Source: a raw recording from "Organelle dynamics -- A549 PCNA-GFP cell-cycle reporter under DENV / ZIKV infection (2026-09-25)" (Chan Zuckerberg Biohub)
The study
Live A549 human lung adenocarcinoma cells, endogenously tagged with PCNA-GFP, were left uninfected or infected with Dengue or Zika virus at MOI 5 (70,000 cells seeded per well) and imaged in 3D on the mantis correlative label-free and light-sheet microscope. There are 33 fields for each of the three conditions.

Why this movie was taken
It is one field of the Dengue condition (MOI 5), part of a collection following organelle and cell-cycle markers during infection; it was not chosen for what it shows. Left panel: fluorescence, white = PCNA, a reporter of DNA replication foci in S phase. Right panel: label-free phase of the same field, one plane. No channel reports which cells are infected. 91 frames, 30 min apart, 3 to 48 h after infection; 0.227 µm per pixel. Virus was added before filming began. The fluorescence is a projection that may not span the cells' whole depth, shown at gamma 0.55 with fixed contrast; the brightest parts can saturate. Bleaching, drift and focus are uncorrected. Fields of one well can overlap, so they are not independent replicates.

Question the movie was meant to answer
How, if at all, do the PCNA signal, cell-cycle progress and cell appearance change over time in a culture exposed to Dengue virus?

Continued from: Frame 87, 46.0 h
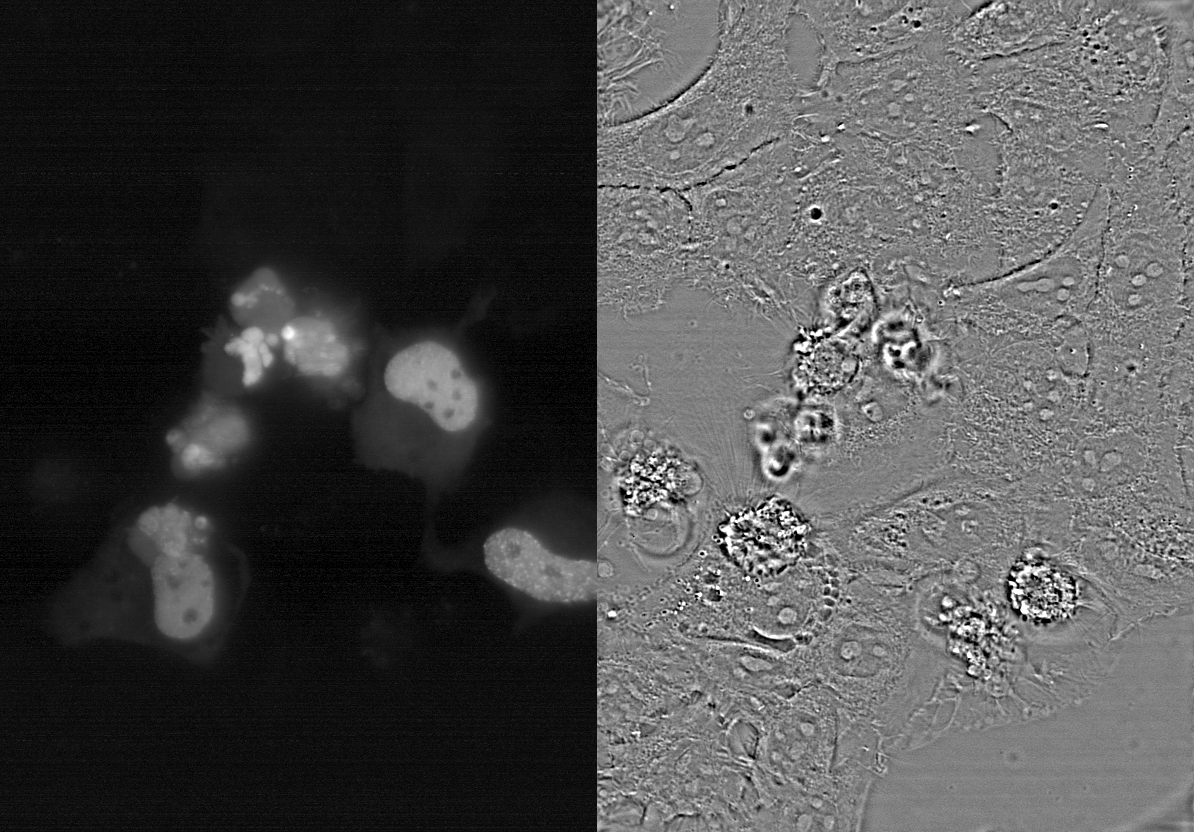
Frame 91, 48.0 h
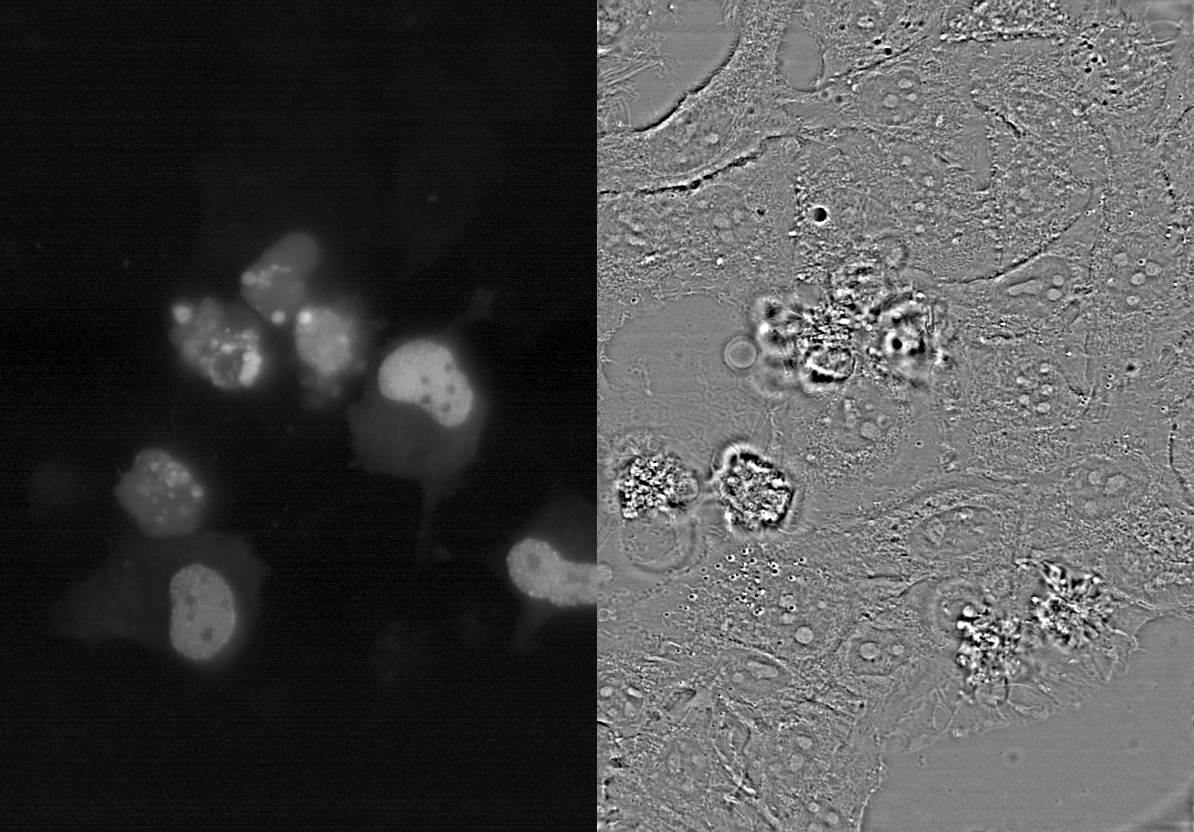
The surviving partner of the stacked pair recovers as its dead neighbour pulls away. Its large peripheral spaces are gone by 47.0 h and its PCNA-bearing cytoplasm fills in around an intact nucleus, leaving only small vesicles. So this change is reversible, and neighbour contact may have contributed. The neighbour tightens into a ball with PCNA in small lumps, while the dying 14 h daughter's lumps become bright shells around dark spaces and its remains merge with the older dying cells by 47.5 h, fitting late apoptosis.

The rounded lower-edge cell yields no clear daughters and turns into a ragged, blebbed mass from 47.0 h, so death is likelier than mitosis.

The edge nucleus loses most of its focal contrast between 46.0 and 48.0 h, too soon for a full S phase. Brief repair or an aborted round of replication fits better, though local tilt out of focus is possible. The large neighbouring nucleus stays diffuse, about 24 h after replication ended.

Overall, early cycling gives way to reporter cells held after S phase and to scattered late death, while scarcely labelled cells keep dividing. Uninfected fields filmed the same way show at most one blebbed body each at 48 h, so the deaths fit exposure to Dengue, but without an infection marker no single death can be assigned to it.

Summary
PCNA clamps polymerases to replicating DNA, so its foci mark S phase and grow larger and brighter toward its end (PMC5464964). It is diffuse in G1 and G2 and spills into the cytoplasm at mitosis. Early on the A549 cells cycled: reporter cells divided at about 4, 6 and 14 h. The 14 h cell had first spent at least 8 h in S phase and about 2 h in G2. The four older daughters loaded PCNA foci at about 11 to 12.5 h, and all four lost them between 22.5 and 24 h. None was then seen to divide; the edge nucleus regained weak foci briefly at 45 to 47 h. The two 14 h daughters never showed foci. Scarcely labelled neighbours still divided at 41.5 and 44.5 h.

Two reporter cells that had never cycled blebbed and collapsed at 20 to 21.5 h, probably by apoptosis. A third PCNA-bearing dying body stood at the field edge at 27 to 32.5 h. Vacuole-like spaces appeared at 31 to 32 h and resolved in two of three cells by about 35 h. Scattered deaths followed from 37.5 h, including both 14 h daughters by 42.0 h (one less distinctly) and one presumed G2 cell at 45.5 h. Three distinct labelled nuclei remained at 48 h.

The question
The movie answers partly. It shows clearly how this culture changed: focal S-phase PCNA at 3 and 15 h gives way to diffuse nuclei at 24.5 and 32.5 h, then to condensed or fragmented PCNA in dying cells at 48 h. Three uninfected fields of the same experiment give a comparison. There, reporter cells still entered S phase after 30 h, and three went from S phase to mitosis in about 4.5 to 6 h; here four cells waited up to 24 h. At 48 h each uninfected field held at most one blebbed body, against about eight here and more in two other fields of the Dengue well. So death, and perhaps the hold after S phase, fit Dengue exposure better than imaging damage alone. The long G1 of the 14 h daughters does not separate them: uninfected daughters took about 15 to 27 h. No marker identifies infected cells, each condition is one well, and few cells carry clear reporter. Divisions up to 44.5 h argue against a culture-wide cycle block.

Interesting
1. Four sister reporter cells ended S phase within about 1 h and none divided afterward, while scarcely labelled neighbours kept dividing. Infection, replication stress, an effect of the tag in virus-exposed cells, or chance could explain this. I am fairly sure of the pattern, unsure of the cause. Score G2 length in every field of both wells, and stain for p21, cyclin B1, γH2AX and Dengue NS3 or envelope protein.

2. Vacuole-like spaces formed and resolved within hours, and again around the stacked pair from about 43 to 47 h. Similar compartments fill cells in another Dengue field and were not seen in the uninfected frames I compared. They could be reversible ER or endosomal swelling, or retracted margins resealing. Reversal is clear; true vacuoles are supported in one cell, where they excluded PCNA. Use ER and endosome markers, a membrane dye and viral staining.

3. The first two cells to die carried fixed bright spots over refractile bodies. The spots dimmed steadily while nuclear PCNA did not, so they are probably autofluorescent or trapped material and not replication foci. Later deaths included their neighbours. Prior damage, or harm spreading from dying cells, are possible; confidence is low with two cells. Test with lysosome and aggregate markers, a caspase-3 reporter, and ablation of single cells.

